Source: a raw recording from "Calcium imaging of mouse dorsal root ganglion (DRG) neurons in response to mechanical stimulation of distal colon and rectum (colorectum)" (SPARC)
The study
The authors remove mouse colorectum with its spinal nerves and attached T12 to S1 ganglia, keep them in Krebs solution at 32–34°C, and test which sensory neurons respond to mechanical and chemical stimulation of the colorectum, and where they lie.

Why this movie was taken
It is one of many recordings made to survey mechanical responses, before chemicals, in single neurons across whole ganglia. This is the L6 ganglion of a female, 29.9 weeks, saline group. The stimulus, inferred from the file name, is probably graded colorectal distension (15 to 60 mmHg); onset times are not recorded. VGLUT2 neurons express GCaMP6f (brighter when calcium rises); only a small share serve the colon. Top: widefield fluorescence, reduced in size. Bottom: same field, aligned and lightly smoothed, showing local rise over baseline relative to surroundings (black none, white 5%). It hides field-wide changes; movement, focus shifts or debris can light it up, and rings or crescents when tissue shifts are probably dust. 175 frames, one in 12 of 2100, so brief events may be missed; no time stamps (complete recordings last about 30–35 s). Scale unknown.

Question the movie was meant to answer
Do any neurons in this ganglion change their calcium signal during the recording, and if so which, when and for how long?

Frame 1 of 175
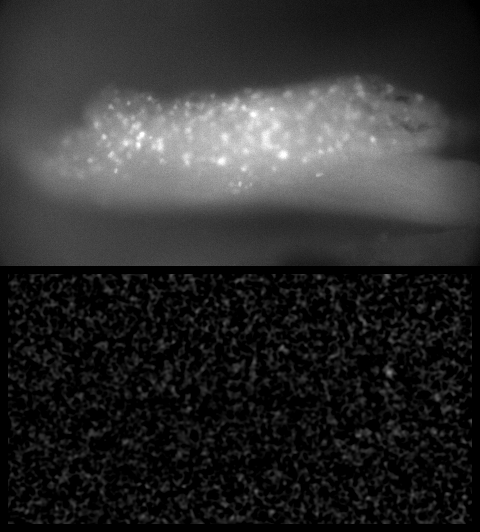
The L6 ganglion holds the cell bodies of sensory neurons whose single axon splits, one branch running to peripheral tissue and the other into the spinal cord. Some of these neurons supply the colorectum through the pelvic nerve, as known from other work, but most serve skin, muscle or other viscera. When the gut wall stretches, mechanically gated channels in the endings depolarise the axon; spikes that reach the soma open voltage-gated calcium channels, and GCaMP6f in the VGLUT2 neurons brightens. Distension, if that is the stimulus, should therefore pick out a few scattered cells, with low-threshold afferents joining before high-threshold ones.

At present the ganglion looks largely quiet. Many somata stand out as bright points packed along its body, while the paler band beneath them is probably nerve root or axon bundle. That resting brightness reflects indicator amount, depth and baseline calcium together, so a bright cell is not necessarily a firing one. The local-rise map shows mostly noise-level flicker, with one faint compact spot near the end of the ganglion with dark clefts. It could be a neuron with slightly raised calcium, perhaps spontaneously active, but a single frame cannot separate that from noise or slight movement.

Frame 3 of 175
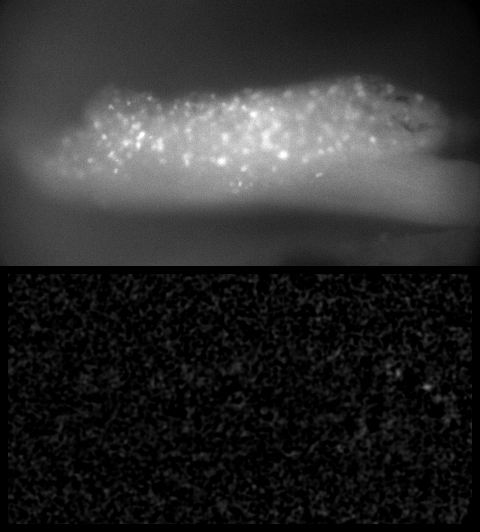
No neuron has clearly started to respond; the ganglion remains close to rest. The bright somata keep their relative brightness, and the local-rise map shows no new compact, soma-sized signal in the main cell-rich body.

The weak signals near the clefted end are still too faint to call. The spot I raised as a possible neuron fades and gives way to a dimmer pair beside it, while another small spot appears at the edge of a dark cleft and lasts through both new frames. A dark edge sliding against brighter tissue could produce such patches, but this end stays in register with the rest of the ganglion to within a few per cent of a soma's width, so movement has no direct support. A calcium transient in a soma should stay on one cell and, with GCaMP6f, usually fade over several tenths of a second or longer, since the cell must pump out or buffer the calcium. Weak spontaneous firing beside the cleft therefore remains as open as noise.

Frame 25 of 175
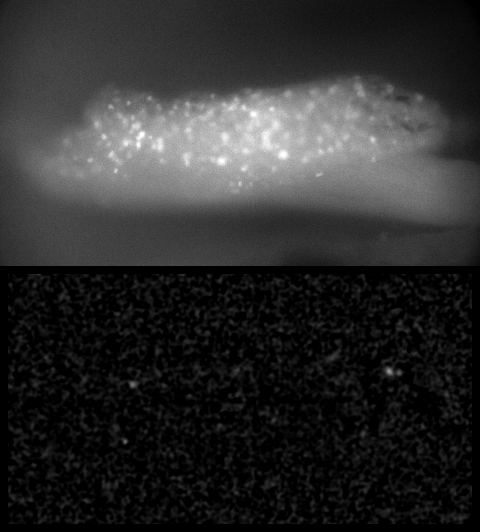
Most of the ganglion is still at rest, but one small candidate response has appeared in the cell-rich end, away from the clefts. A compact point at its lower margin, faint by frame 10, is clear at frames 14 and 18 and dimmer but present at 25. It stays in place, rises about 6% over baseline, and a small dot is visible there in the raw image. That fits a neuron firing a short train, its calcium then being pumped out, over roughly 3 s if sampling is even. It is smaller than most somata, however, so a bright particle remains possible.

A second spot, in the dense cluster above it, rises only from about frame 23 and is plain at frame 25, so it needs to persist before it counts as a response.

Beside the cleft, the paired spots vanish at frame 10, return and fluctuate, while the cleft-edge spot has gone by frame 18. The somata around them neither shift nor blur measurably, so one or two weakly, irregularly active neurons now fit better than movement, though the signals are small. Such scattered cells could be spontaneously active or early distension responders.

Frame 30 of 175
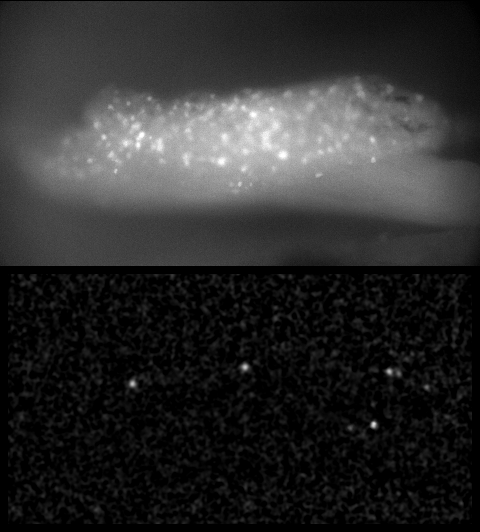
Scattered neurons are probably being recruited one after another: calcium is now raised in at least two separate cells in the cell-rich body. The spot in the dense cluster, which I held back at frame 25, stays on one soma through every frame and strengthens, so it now counts as a likely response. A second soma, mid-ganglion near the upper margin, rises at frame 28 and is still high about 0.4 s later. Such a quick rise that holds fits a continuing spike train, with calcium entering faster than the cell clears it.

A third, at the lower margin toward the clefted end, appears abruptly at frame 30 and brightens in the raw image too. Fainter spots appear near it and at the cleft edge in the same frame. A bright soma close by keeps its position, width and brightness, so several cells sharing a new drive is likelier than tissue sliding or refocusing.

The earlier lower-margin candidate is gone by frame 27, as expected for a transient or a passing particle. The stronger member of the cleft pair persists, making a neuron more plausible. Near-together onsets would suit the start of a gut stimulus, with differing distension thresholds spreading them, but spontaneous firing remains possible.

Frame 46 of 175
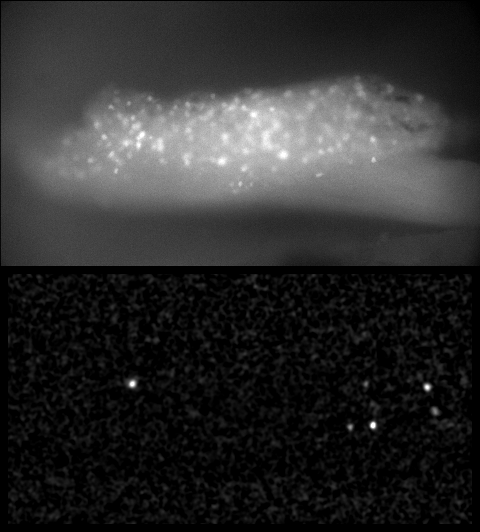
At least two neurons are now behaving differently: one mid-ganglion has completed a transient, while the soma in the dense cluster keeps its calcium raised. The mid-ganglion cell, about 10% above baseline at its peak, stays high to about frame 38, dims through frames 41 and 43, and is gone by 46, roughly 3 s in all. A decline over about a second or more fits firing that slowed or stopped, with calcium then extruded or buffered. The cluster neuron strengthens and holds for about 4 s so far, probably through continued spiking. These could be rapidly and slowly adapting afferents, but without stimulus timing that is a guess.

Toward the clefts a group of cells joins. The lower-margin spot and its weaker neighbour rise together by frame 33, then barely change, and a deeper soma between mid-body and clefts is weakly raised from about frame 32. The pair by the cleft fades as the cleft-edge spot and another below it strengthen. Each stays on its own spot while the bright soma beside the lower-margin pair neither moves nor refocuses, so separate afferents adapting and joining explain this exchange better than shifting tissue. The small point at the cell-rich lower margin is weakly raised again from 36 to 42.

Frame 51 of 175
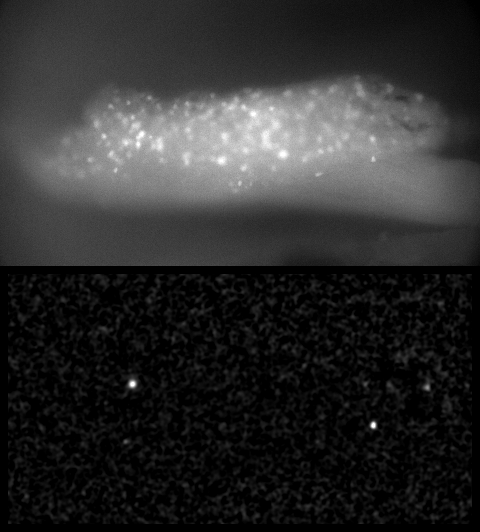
The neuron in the dense cluster is still holding its calcium high, now for about 5 s, with no visible decline. Entry is evidently still matching clearance, probably because spikes keep arriving. A sustained discharge like this would suit a slowly adapting afferent under maintained stretch, but ongoing spontaneous firing would look the same.

Toward the clefted end, the weaker signals die away together within about a second: the lower-margin neighbour and the spot below the cleft edge are almost gone by frame 49, and the cleft-edge spot fades steadily to a weaker signal by frame 51. The surrounding somata stay where they were and as sharp as before, so this looks less like tissue settling than like several neurons losing a shared drive, as they would if gut stretch eased. The strong lower-margin spot does not yet follow them; its calcium may simply be high enough that clearance takes longer, or the display ceiling hides a fall.

A very faint spot in frames 50 and 51 sits where the earlier candidate lay at the lower margin of the cell-rich end, so that cell may be starting another short bout.

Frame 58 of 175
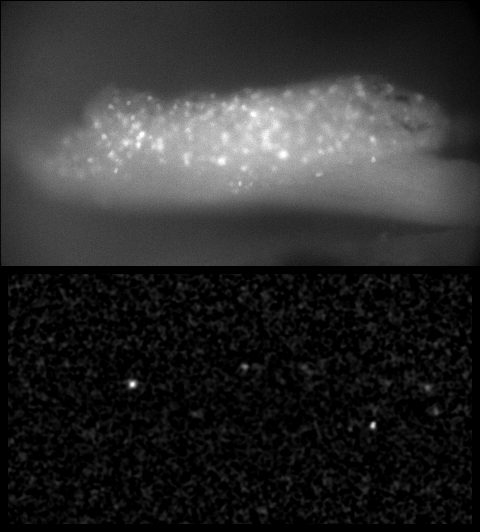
The neuron in the dense cluster keeps its calcium raised, now for over 6 s. Its signal is slightly smaller by frame 58, so spike-driven entry may be starting to fall behind clearance, although this dip is too small to call an end to firing.

The mid-ganglion soma near the upper margin that fired earlier is active again: a faint, compact signal appears at frames 53–54 and stays through frame 58, centred on the same spot to within a small fraction of a soma's width. Its persistence for most of a second suggests a weak discharge, far below the first.

At the lower margin toward the clefted end, the strong spot dims by frames 55 to 57 as the cleft-edge spot is nearly lost, then brightens at 58 as the cleft-edge signals return, after a lull of about 1.5 s. A bright soma beside it keeps its position, width and brightness throughout, so this shared timing points to several neurons driven together, easing and then re-excited, rather than a particle moving with the tissue. A second step of gut stretch would do this, but its timing is not recorded. The faint lower-margin spot at the cell-rich end peaks near 53 and fades, a third brief bout at one place.

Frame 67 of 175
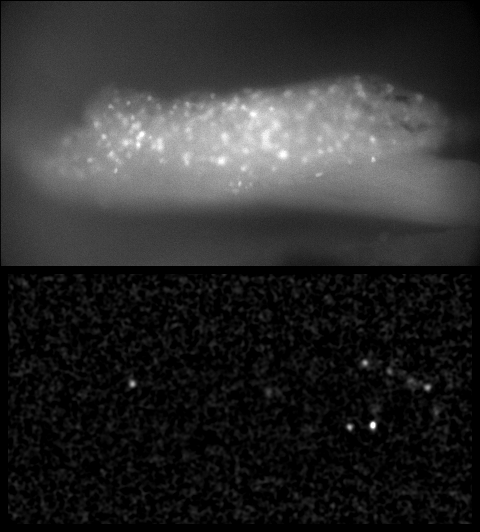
The dense-cluster neuron is losing calcium: its signal stays strong to about frame 62, then shrinks to well below its earlier level by frame 67, though still above baseline after about 8 s. Spike-driven entry has probably slowed, letting pumps and mitochondria gain on it. The slow decline would suit an adapting afferent or falling stretch, but without stimulus timing I cannot choose. The mid-ganglion soma active again at frame 58 is nearly lost at 59 and gone by 61, so this bout was brief. A soma among the crowded mid-ganglion cells rises weakly from about 59, and another in the dense cluster flickers at 60–64.

The clefted end brightens more broadly. The lower-margin spot and its neighbour strengthen together, a compact spot near the upper margin appears by 61 and persists, and diffuse patches spread beside the clefts. The bright soma among them does not move or sharpen, so several neurons joining a second episode of shared drive fits better than that end tilting. The blurred patches are probably active cells lying out of focus. Recruitment of new cells beside returning ones would suit a higher pressure, though pressure is not recorded.

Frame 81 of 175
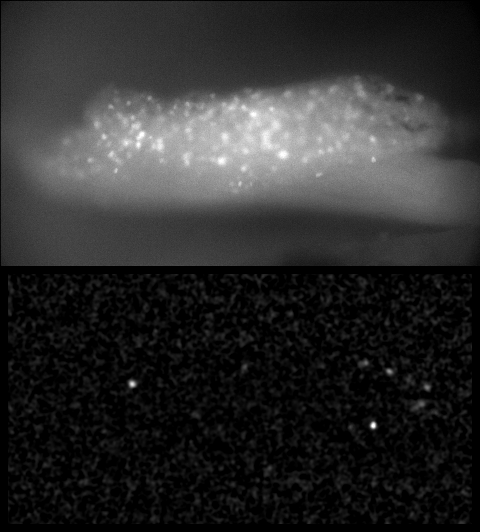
The dense-cluster neuron is firing more strongly again, so my frame 67 reading that its calcium was running down was premature. Its calcium stays low but above baseline through about frame 74, then climbs over roughly a second and is clearly higher at frame 81, still on the same soma. Spike-driven entry has probably overtaken clearance once more, making this one episode of over 10 s with a dip. Bursting or a change in gut stretch could each cause this; stimulus timing would be needed to choose.

In the cell-rich body, the upper-margin mid-ganglion soma gives two more very brief bouts, at 70–72 and 78–81, each on the spot where it first fired. Sparse spikes would be enough. At the clefted end, the compact upper-margin spot fades over about 2 s, as a neuron's calcium would when firing slows, while a nearby spot returns at frame 79 and the cleft-edge spot peaks around 74–76 and dims. These cells rise and fall separately on fixed positions, which movement of that end as a whole would not produce. The strong lower-margin spot persists as its neighbour fades, so sustained firing is likely; the display ceiling may hide its changes.

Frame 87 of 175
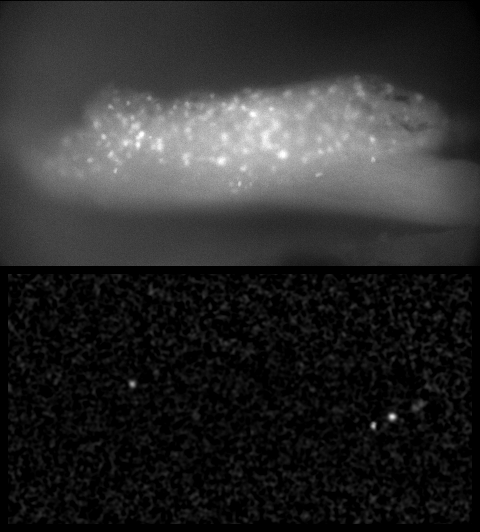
One more neuron is probably starting to fire at the clefted end just as its neighbours fall quiet. Between the lower-margin spot and the clefts, a compact signal emerges by frame 84, then climbs steadily in one place to become the brightest in the map at frame 87, about 7% over baseline. A smooth rise over about half a second fits GCaMP6f summing calcium from a spike train, although the cell is dim at rest and hard to see in the raw image.

As it grows, the upper-margin spots nearly vanish by frame 85, the cleft-edge spot is weak by 86, and the lower-margin spot dims. This is a second shared fall, like that around frames 49–56. A refocus that lit the new spot should have lit it then too, and it did not; nor do nearby bright somata shift or blur. A cell released or excited as the others lose drive is the better reading, for instance one responding to gut shortening or unloading, though that is a guess.

The dense-cluster neuron's renewed rise has turned over: its calcium declines over about a second yet remains raised. Its firing is probably slowing again, giving a fluctuating discharge rather than a steady plateau.

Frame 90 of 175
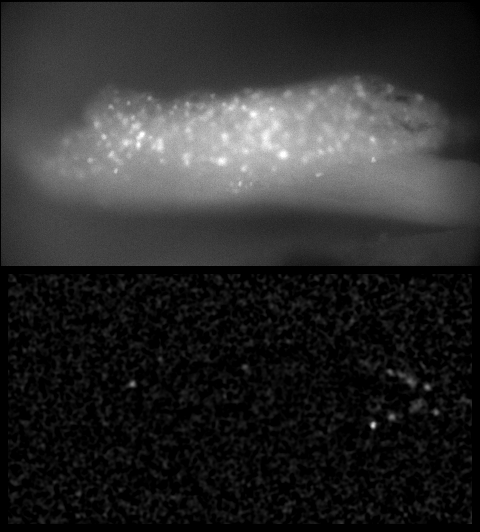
The newest active cell at the clefted end is already stopping, as the neurons around it start again. Its signal holds through frame 88, dims at 89 and is weak by 90, so its discharge lasted little more than a second before the cell began clearing its calcium. Over the same frames the upper-margin and cleft-edge spots return, a streak spreads between the upper-margin spots, and the lower-margin spot brightens. This is the third time these cells have switched on together, and the last two starts are about 6 s apart. Each signal comes back in its old position and the somata among them stay put, so a repeated shared drive explains the exchange better than rocking tissue. A stepped gut stimulus would pace them like this, but that is inferred, since no onset is recorded.

The dense-cluster neuron does not take part in this exchange. Its calcium stays raised and declines only slightly, so it is probably still firing at a reduced rate. The upper-margin mid-ganglion soma gives another very brief bout at 89–90, on the same spot as its first response.

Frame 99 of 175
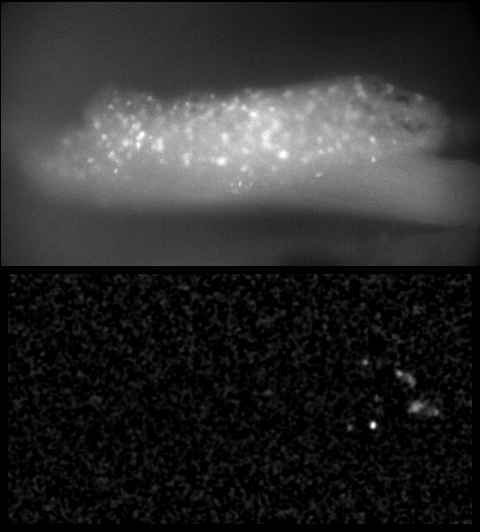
The dense-cluster neuron has now recovered: its calcium falls steadily from about frame 92, is faint by 97 and cannot be told from background at 99. A decline spread over about 1.5 s suggests firing tapered or stopped and pumps cleared what had entered. The whole episode ran from about frame 23, some 14 s including the dip, and is the longest response so far. Adaptation or the end of a spontaneous discharge could have ended it; it faded while cells toward the clefts stayed active, so loss of a drive common to all is less likely.

At the clefted end, the cell that fired around frame 87 is lost by 92–93, while signals along the upper margin and clefts persist in a different pattern from before. Beads in the upper streak fade and brighten in turn and patches by the cleft broaden and merge, probably several cells at different depths with the deeper ones blurred. The lower-margin spot stays bright and fixed throughout, in keeping with sustained firing. In the mid-ganglion, the soma among the crowded cells is weakly raised again from about frame 90, and the upper-margin soma gives one more bout at 96–97.

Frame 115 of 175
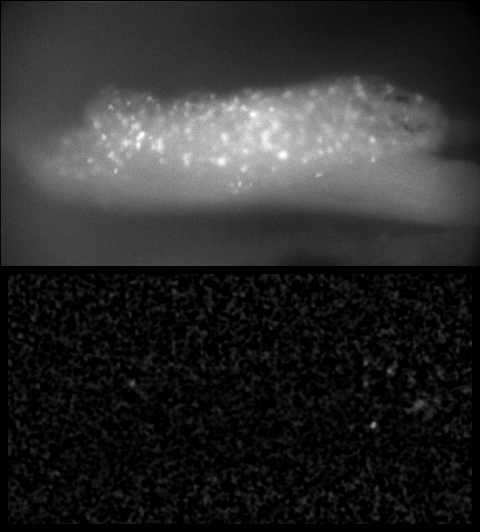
The dense-cluster neuron has begun firing again after a quiet gap of little more than a second. A compact calcium signal rises at frames 105–107 and lasts through frame 115, much weaker than the earlier response but centred on the same soma, so it is the same cell. A short or low-rate spike train would be enough. The upper-margin mid-ganglion soma also gives a longer weak bout, rising at 107, peaking at 111–112 and gone by 115, and a cell at the lower margin beside a very bright soma rises briefly around 108–110.

At the clefted end, almost everything then fades together. A point beside the lower cleft brightens strongly at 107–110, then weakens, and by 115 the cleft patches and upper-margin spots are nearly lost. The lower-margin spot also dims, gradually from about 107, and its neighbour is going. The crowded mid-ganglion soma drops out at 113–114, in step with them. With neighbouring somata unmoved and equally sharp, calcium clearance in many cells after a shared drive ends fits best, as if gut stretch had eased for a third time; the stimulus itself is not recorded.

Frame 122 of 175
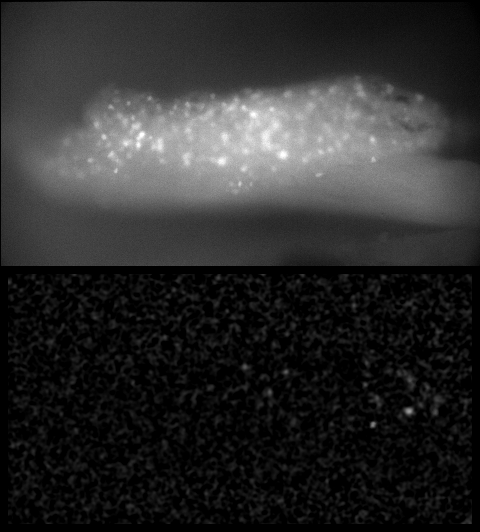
The ganglion briefly returns close to rest, then several neurons light up together. The weak dense-cluster response dims through frame 117 and is gone by 119, giving about 2.5 s in all, as expected if a short or low-rate discharge ended and the soma cleared its calcium.

At the clefted end, the upper-margin and cleft signals are lost by 119. The lower-margin spot falls to a tiny remnant at 119–121, then returns within about 0.2 s at 122 along with many neighbours. This fourth shared onset comes about 6 s after the third, and once more no nearby soma moves or refocuses, so re-excited afferents are likelier than a particle carried by the tissue. The strongest new signal, below the lower cleft, is faint at 121 and compact by 122, on the spot that was brightest near frame 109.

Three faint mid-ganglion spots also appear by 122. The uppermost is the upper-margin soma in another brief bout, and the one among the crowded cells is where calcium was weakly raised in the previous two episodes. Both therefore gain weight as neurons; the third, hinted at before 122, still has to persist.

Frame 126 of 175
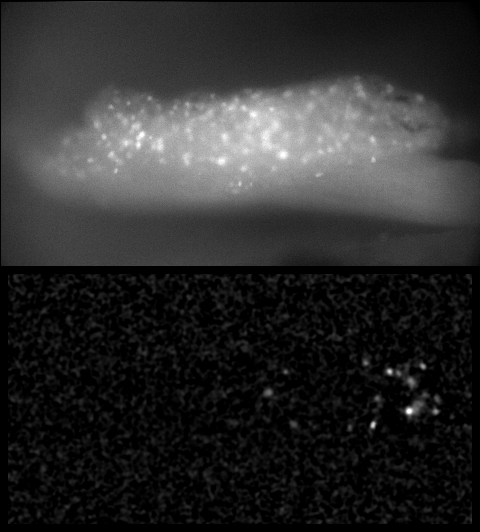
The clefted end keeps brightening as a group, now over a wider area than in any earlier episode, while a mid-ganglion neuron fires along with it. Of the three faint mid-ganglion spots, the uppermost is nearly lost by frame 124 and a second peaks around 124, then fades. The third, within the crowded mid-ganglion somata, strengthens to about twice its level in the previous two episodes and holds its place, as expected if a stronger spike train is sustaining calcium entry. A fainter spot near a bright soma at the lower margin emerges again at 125–126, where one flickered near 109, so it is not yet a response.

Below the lower cleft, the compact signal climbs to the brightest in the map, and a small dot is now clearer there in the raw image, as in a firing neuron. Upper-margin points and diffuse cleft patches rise over the same frames, while the bright somata between them neither shift nor sharpen. Several afferents crossing threshold together therefore explain the shared rise better than tissue tilting into focus. If gut pressure is being stepped up, more cells and larger signals are what a higher step should bring, but that is inference. The dense-cluster neuron remains silent.

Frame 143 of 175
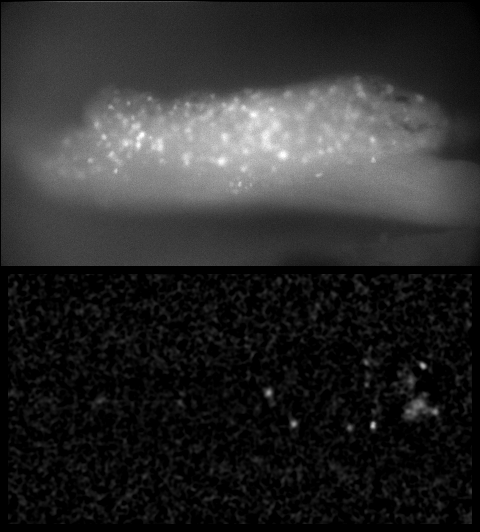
Two mid-ganglion neurons are now probably holding a sustained discharge. The soma among the crowded cells keeps its calcium raised throughout and strengthens gradually, about 4 s since it rose at frame 121. The fainter lower-margin signal next to a bright soma, which I held back at frame 126, is clear by frame 132, dips near 137 and recovers by 140, always in the same place, so it now counts as a likely response. Its bright neighbour does not change or shift and no dark flank appears beside it, so displacement is unlikely. Recruitment at higher distension pressure is a guess.

At the clefted end, most signals stay up with them. The compact signal below the lower cleft sinks into a persistent diffuse patch by about frame 130 and briefly strengthens again near 140, as a neuron with fluctuating firing above blurred, deeper cells might. Upper-margin spots fade at different times, one brightening again by 143, and the deeper soma toward the clefts is weakly raised from about 130 to 137. Independent timing on fixed positions suits separate neurons rather than moving tissue. The strong lower-margin spot holds, and the dense-cluster neuron that fired earlier shows no new response.

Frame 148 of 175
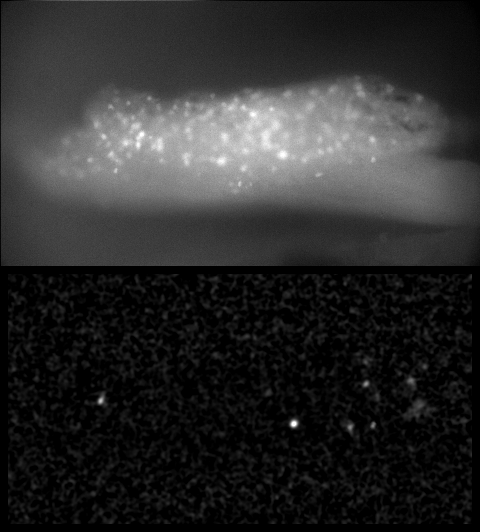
The two mid-ganglion neurons now part ways. The soma beside the bright cell at the lower margin climbs sharply between frames 144 and 146, within about 0.4 s, and stays at the display ceiling through 148. A faster spike train probably now drives calcium in faster than the cell clears it, and the compact, round form with an unchanged bright neighbour argues against displacement. The soma among the crowded cells fades from about 146 and is much weaker by 148, ending roughly 5 s of raised calcium as firing slowed or stopped.

A soma in the dense cluster also switches on, faint at 143–144 and clear from 146, rising about 6%. It is not the neuron that fired for 14 s earlier: it lies several soma widths away, beside another bright cell, where only a brief flicker was seen near frame 62. Its slightly drawn-out shape leaves some contribution from its bright neighbour possible.

At the clefted end, patches and the lower-margin spot dim, while the lower-margin neighbour and the deeper soma strengthen. The crowded soma fades with the first group, as it did when earlier shared episodes ended. These cells are probably losing a common drive, perhaps as gut stretch eases, while others are released or keep firing.

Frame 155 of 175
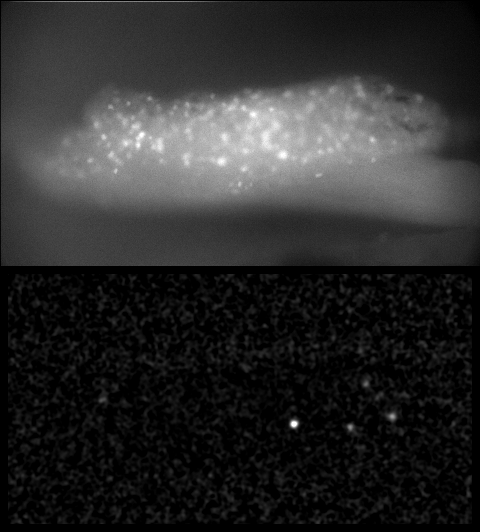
The mid-ganglion neuron at the lower margin is still firing strongly, while the second soma in the dense cluster is shutting down. The first keeps its calcium at the display ceiling through frame 155, nearly 2 s since its sharp rise, on the same compact spot, about 10% above baseline in the raw image; spikes are probably still arriving fast enough to match clearance. It holds while signals toward the clefts end, so it has outlasted whatever drove them. The dense-cluster soma dims gradually from frame 149 to a trace by 155, as expected when a short discharge ends and pumps clear the calcium.

At the clefted end, the lower-margin spot is lost by 151 and the diffuse cleft patches by 153. A compact spot emerges between them on exactly the place that was active around frame 87, again as its neighbours fall quiet. The return to one fixed position, with surrounding somata unmoved, favours a neuron that fires when the others lose drive; this is two occasions only, and an earlier lull around frame 115 lacked it. The lower-margin spot's neighbour outlasts them, so it is probably a separate active cell.

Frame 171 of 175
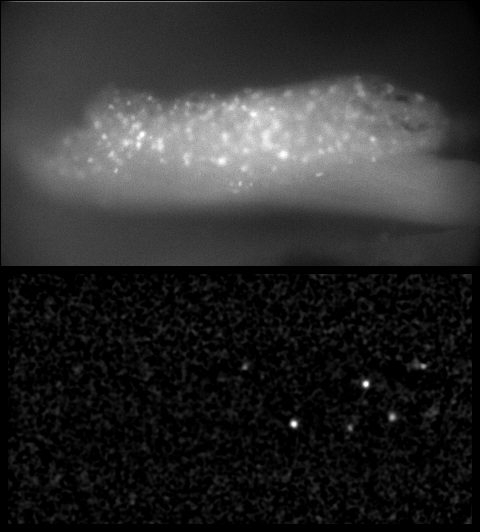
A second neuron has joined the strongly active lower-margin cell. It lies deeper in the ganglion, between the mid-body and the clefts, on the soma that was weakly raised around frames 32–53 and again near 148. That signal is faint through frame 158, climbs over about a second to bright by 163, then holds on the same compact spot to 171. This course fits GCaMP6f summing calcium from a growing spike train, then entry matching clearance. It starts after the shared activity at the clefted end has ended, so it may be afterdischarge, spontaneous firing or a drive of its own rather than a higher-threshold response.

The lower-margin neuron stays near the display ceiling, now for nearly 5 s, while the second dense-cluster soma is silent from about 158. Toward the clefts, the compact spot dips near 158 and then strengthens, and a streak returns along the upper margin, so a few cells there stay active at a modest level. Surrounding somata do not shift, so movement is not needed to explain the new signal. The upper-margin mid-ganglion soma gives four more brief bouts, near 156, 162, 167 and 171, on the same spot as its first response.

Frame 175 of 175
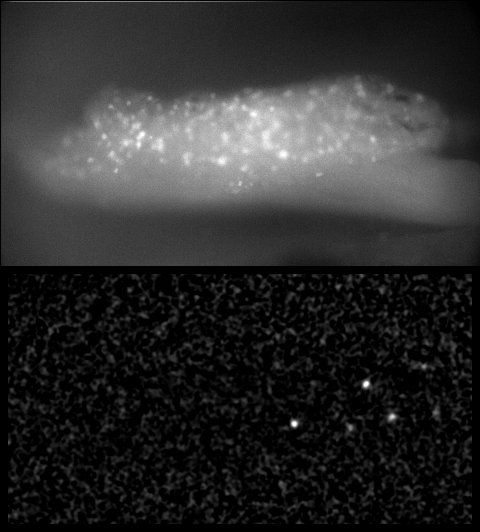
The recording ends with two neurons probably still firing, so their response durations are minimum values. The lower-margin mid-ganglion cell stays near the display ceiling, more than 5 s after its sharp rise and about 9 s after its signal became sustained. The deeper cell toward the clefts also holds, over 3 s from onset. Neither moves nor visibly declines, so continuing spikes probably still balance calcium clearance.

Over the same 0.7 s, the mid-ganglion upper-margin soma falls back to baseline by frame 174, ending the latest of its many brief bouts. The upper-margin streak weakens and returns in part. Of the two dimmer spots below the deeper neuron, the one by the lower margin is steady and the one nearer the clefts creeps up, so both are probably weakly active cells. The grainier final frame is probably weaker smoothing at the end of the recording, not new activity.

Overall, a few scattered neurons changed calcium at their own times, the dense-cluster cell for longest, while a group toward the clefts switched on together in four episodes. Those episodes look paced by a stimulus, probably distension, but no recorded onset proves it.

